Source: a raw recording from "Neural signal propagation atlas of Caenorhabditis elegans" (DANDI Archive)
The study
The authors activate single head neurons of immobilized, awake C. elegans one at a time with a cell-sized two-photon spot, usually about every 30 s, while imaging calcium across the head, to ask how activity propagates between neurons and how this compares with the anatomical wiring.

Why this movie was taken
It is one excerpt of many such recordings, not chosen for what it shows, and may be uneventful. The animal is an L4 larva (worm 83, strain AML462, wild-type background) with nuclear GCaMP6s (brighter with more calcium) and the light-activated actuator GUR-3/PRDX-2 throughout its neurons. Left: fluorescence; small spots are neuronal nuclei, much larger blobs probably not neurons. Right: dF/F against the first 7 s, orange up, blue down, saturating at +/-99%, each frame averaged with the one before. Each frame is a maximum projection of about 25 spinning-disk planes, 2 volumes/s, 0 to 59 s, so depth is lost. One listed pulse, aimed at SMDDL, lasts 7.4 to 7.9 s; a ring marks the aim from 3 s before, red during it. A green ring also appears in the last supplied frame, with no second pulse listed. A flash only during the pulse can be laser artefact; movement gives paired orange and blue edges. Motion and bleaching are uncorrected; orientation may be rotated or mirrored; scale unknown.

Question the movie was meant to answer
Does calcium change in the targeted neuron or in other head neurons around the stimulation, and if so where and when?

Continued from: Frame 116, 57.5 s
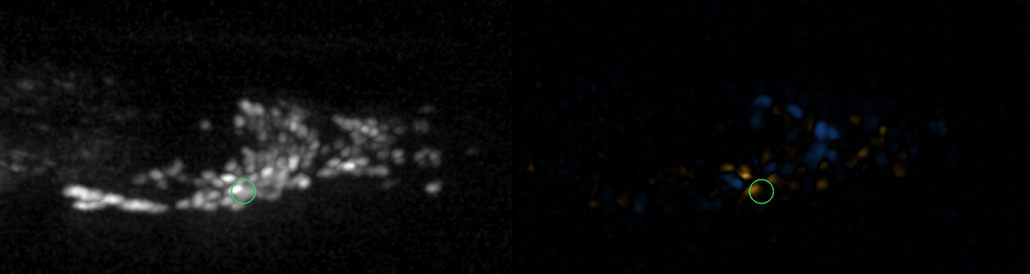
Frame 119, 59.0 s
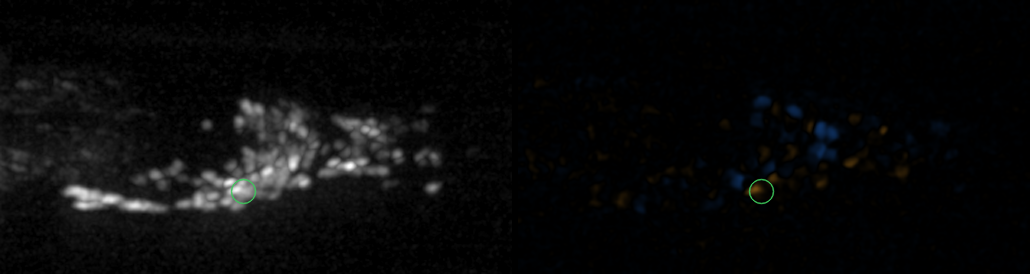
SMDDL, or the neuron overlapping it, is approaching rest about 51 s after the light. Its rear-dorsal patch is still positive but soft, and the gain averaged over the ring is about a quarter of its peak. The decline has been gradual for half a minute, so this is more than one flicker. The nucleus just behind the patch has also stayed dim since about 15 s, but its tissue has returned to place between squeezes. Its loss is probably falling calcium, not a shift feeding the off-centre gain.

The tissue behind SMDDL relaxes: a bright nucleus pushed dorsally at 57.5 s slips back ventrally by 58.0 s, and the paired gain disappears by 58.5 s, one step later because of averaging. The ventral nuclei just ahead of the nerve ring stay bright after their rise near 55 s, while the nerve-ring pair stays low.

The movie therefore supports a slow, long calcium rise beside the aim. Spread remains unproven: the front-dorsal nucleus and an anterior dorsal nucleus rose only after the pulse, in a plausible order, but once. The other gains began before the light or wavered with movement.

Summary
Each head neuron reports its activity through nuclear GCaMP6s, so calcium entering during depolarization appears slowly and smoothed. Light through GUR-3/PRDX-2 should depolarize SMDDL, a ventral-ganglion motor neuron for dorsal head bending (PMC6010301), whose partners may then respond.

The network was already active. From about 2 s a nucleus dorsal of SMDDL, two ahead of it and a pair beside the nerve ring rose, and ventral nuclei farther forward faded, all before the 7.4 to 7.9 s pulse. The ring flashed with the laser at 8.0 s and fell back. SMDDL, or an overlapping neuron, then rose from 9.5 s, reached the display ceiling by 13 to 14 s, peaked before about 28 s and declined slowly to about a quarter of its peak at 59.0 s. A second nucleus on the front-dorsal side of the aim followed about 2 s later, and an anterior dorsal nucleus rose from 16.5 s. The nerve-ring pair fell from about 10 s and stayed low. Brief tissue displacements recurred and complicated short dips, but bleaching was negligible.

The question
Yes at the target, probably. The build-up after 9.5 s comes too late for laser scatter, and a target in another worm of this dataset (ASGL) showed the same flash, drop and climb. The gain is off-centre and there is one pulse, so an adjacent nucleus or spontaneous activity remains possible.

Other neurons change too, but spread from SMDDL is not proven. The dorsal neighbour and the two nuclei ahead rose before the light. The front-dorsal and anterior dorsal nuclei rose only after it, and the nerve-ring pair fell after it. Their timing allows signalling from SMDDL, direct light on a close neighbour or spontaneous activity.

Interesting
First, the target's calcium takes until about 50 s to fall to half of its peak, whereas the ASGL response lost half within roughly 12 s of its pulse. This could be a self-sustaining active state, slow GUR-3/PRDX-2 signalling or another cell's activity. Confidence is moderate in the persistence and low in the cause. Repeated pulses, actuator-free controls and an unsaturated display would help.

Second, the nerve-ring pair brightens spontaneously before the pulse and then falls to less than half between about 10 and 27 s, staying low. It could be leaving an active state or receiving inhibition. Confidence is high in the decrease and low in a link to SMDDL. Sham pulses and blocked synaptic release would test this.

Third, ventral nuclei just ahead of the nerve ring fade to about half between 2 and 16 s and switch back on near 55 s, the brightest almost doubling in 2 s. The fade began before the light and little movement accompanies the return, so a slow spontaneous state is likelier than a tilt. Confidence is moderate; longer motion-corrected recordings without stimulation could decide.

